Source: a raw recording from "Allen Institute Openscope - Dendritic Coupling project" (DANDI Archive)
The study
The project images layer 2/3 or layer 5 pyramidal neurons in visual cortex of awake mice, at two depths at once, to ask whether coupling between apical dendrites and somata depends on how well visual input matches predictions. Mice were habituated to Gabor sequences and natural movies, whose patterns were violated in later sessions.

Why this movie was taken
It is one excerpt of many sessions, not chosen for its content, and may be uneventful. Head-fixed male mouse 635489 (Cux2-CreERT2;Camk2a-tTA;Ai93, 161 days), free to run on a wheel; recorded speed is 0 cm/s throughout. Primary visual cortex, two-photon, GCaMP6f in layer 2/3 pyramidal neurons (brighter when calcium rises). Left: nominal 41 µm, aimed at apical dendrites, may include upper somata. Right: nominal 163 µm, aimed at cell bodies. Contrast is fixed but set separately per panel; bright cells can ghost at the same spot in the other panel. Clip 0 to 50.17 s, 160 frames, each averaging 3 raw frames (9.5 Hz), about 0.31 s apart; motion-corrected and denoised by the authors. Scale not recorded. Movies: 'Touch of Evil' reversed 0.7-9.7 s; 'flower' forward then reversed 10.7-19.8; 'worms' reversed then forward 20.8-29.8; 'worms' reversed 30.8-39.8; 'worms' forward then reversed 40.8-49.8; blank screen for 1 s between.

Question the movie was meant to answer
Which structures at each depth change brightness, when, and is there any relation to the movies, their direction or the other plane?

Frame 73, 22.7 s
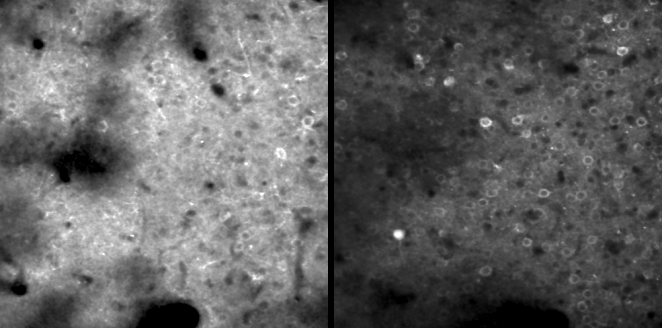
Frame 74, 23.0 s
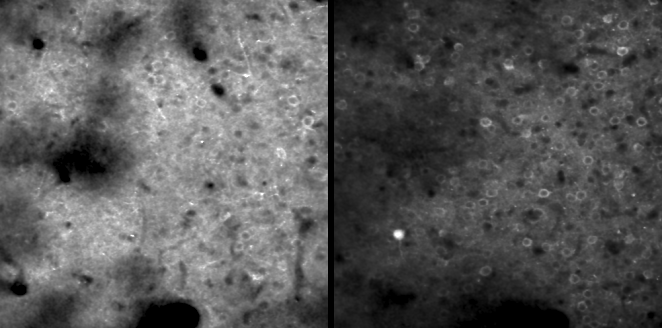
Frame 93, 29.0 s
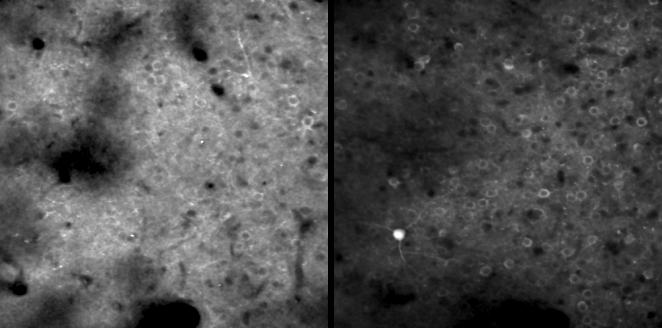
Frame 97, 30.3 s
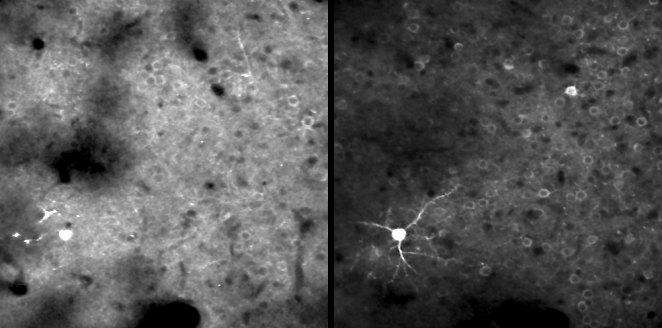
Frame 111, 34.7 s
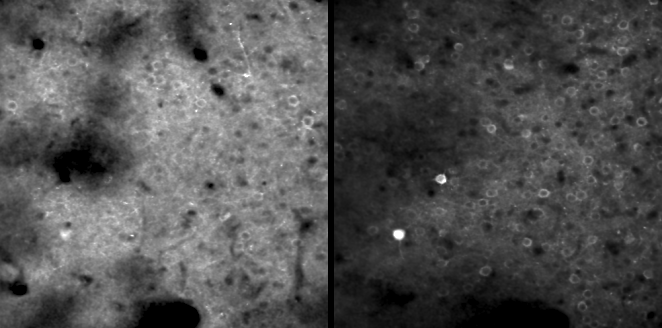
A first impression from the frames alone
Candidate tuft branches stay dark during the neuron's plateau and light only with the full burst. Seen: at 27.1, 28.4 and 29.0 s the deep dendrites are visible, but no shallow branches stand out at the place where they saturate at 30.0 s. They are gone by 31.9 s, while the deep soma remains bright. Their shape and offset do not match a ghost of the deep tree. Inference: if they are this neuron's tuft, coupling looks threshold-like: moderate somatic and proximal activity does not visibly reach the tuft, whereas a strong burst, or a dendritic spike, does. That bears directly on the study's question. No trunk is visible, and a weak tuft signal could hide in the bright neuropil.

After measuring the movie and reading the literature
Shallow branches join some weak events, not only bursts
In one mouse nerve cell, shallow branches that seemed to light only during the strongest burst also brightened faintly in 4 of 7 weaker events and missed 3, so no all-or-none gate is shown but neither is perfectly reliable coupling.

Three tests that would settle the question could not be run: shallow signal against an unsaturated soma, undenoised frames, and a traced trunk. What follows uses one cell, two clips, with deep dendrites standing in for its clipped soma.

The first reader saw shallow branches appear only with this neuron's large burst (about 29.3-30.6 s), not while its deep dendrites were faintly lit before it, and inferred a threshold. The flare is real: three shallow islands, offset from the soma ghost and absent from the deep panel, with no lateral motion.

The darkness before it is mostly a display effect. With gamma undone and local background removed, the shallow mask rises 54 units in the plateau beside 58 in the deep dendrites; no 9-frame stretch of the first 75 frames exceeds 16. This is about five grey levels. By island it is uneven: components 1 and 2 reach 6-10% of their burst size, like the deep dendrites (5.7%), while component 0 stays flat from its local baseline. Component 1 also fails a spatial null. The shallow signal follows the deep with log-log slope 1.10, though a hinge just above noise, below the plateau, fits better than a line.

Two days earlier the cell's components 0 and 1 rose with its deep dendrites before a burst and in two of two bursts, and a line fitted as well as a hinge. Counting all detected events, bursts reached a shallow island in 3 of 3 and weaker events in 4 of 7. The misses count against simple proportionality: at day-159 frame 101 the soma and deep dendrites rose clearly and neither shallow island did. So no step between plateau and burst is shown, but attenuation of weak events is possible.

After the burst, thin dendrites in both planes halve in 0.63 s and the soma ghost in 3.2 s. The lingering soma is a soma-dendrite difference, not a sign that the tuft alone uncouples.

Could processing have made this? Clipping flattens the burst, three-frame averaging blurs only 0.3 s, the single shallow slice samples a few islands, and a 50-s excerpt gives few events. The denoiser could smear or erase weak signals and remains untested.

Seen: co-activation, scaling and misses. Inferred: parentage and back-propagation. A similar picture, tightly correlated tuft signals with about 40% of mainly small somatic events lost, is published for V1 layer 5 (PMC6974354). What remains is a single layer 2/3 example and unequal recruitment of islands, including two shallow-only events that may belong to other cells.

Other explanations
1. Amplitude-dependent coupling: weak events attenuate before the shallow branches, strong ones reach them, softly or with a step. For: misses in 3 of 7 weak events and 0 of 3 bursts; low-range slope 0.70 against about 1 overall; main-clip hinge. Against: the stated step, between plateau and burst, is absent, since plateau-level signal is measurable in both clips; misses may be sensitivity. About 20% for a real attenuation beyond detection limits; about 5% for a true step at burst level. An added dendritic spike in the burst is not excluded.

2. Another cell's branches. Components 0 and 1 follow this cell in bursts on two days, r 0.96 and 0.94 on day 159: about 5%. Component 2 lights alone at frame 148 (+265) and barely responds on day 159: about 25%.

3. Deep-plane crosstalk. The soma ghost is; the branches have no deep counterpart, small deep-panel change and different decay. <3%. A part of the small plateau rise could be shared background (deep control +16 to +27).

4. Axial or lateral motion. Lateral <=0.1 px, surrounding image stable. <3%.

5. Authors' denoiser. Could smear burst signal earlier or erase weak branch signal, making or removing the plateau. Raw frames are not available. The plateau starts with its own rise 2.8 s before the burst. About 8%.

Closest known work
PMC6974354 (opened in passages; Francioni et al. 2019, V1 layer 5, awake mice) is the nearest. Same: soma and tuft of one cell imaged; tuft branches highly correlated (r about 0.92); about 40% of somatic events, mainly small ones, fall below detection in the tuft; branch-specific events <3%, mostly near threshold; soma-dendrite decay differences named as a bias. Differs: layer 5, sparse labelling, gratings or darkness. Left as new: only one layer 2/3 example with the same pattern (weak events 4 of 7, bursts 3 of 3), too small to count as a new result.

PMC10192216 (opened in passages): Allen OpenScope layer 2/3 and 5 somata and apical dendrites; no same-cell pairing in the passages read.

PMC10860604 (not opened, abstract seen): pattern-violation responses in somata and distal apical dendrites over days.

PMC12929537 (not opened, abstract seen): back-propagation calcium in human layer 2/3 slices.

Waters et al. 2003 (supralinear calcium in layer 2/3 tufts) seen only as a reference in PMC6974354; not found, not read.

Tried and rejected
First draft claimed near-linear coupling at 80%; the event count found three weak events without a shallow response, so it was lowered to 65% and narrowed. True soma signal as the x axis: clipped in the deep panel, and the ghost clips too (up to 94% in the main burst; 36-55% in day-159 events), so event sizes at the soma are lower bounds. Day 160 as a replicate: no event. Relation to the movies: one burst across a movie end and the blank cannot support a claim.

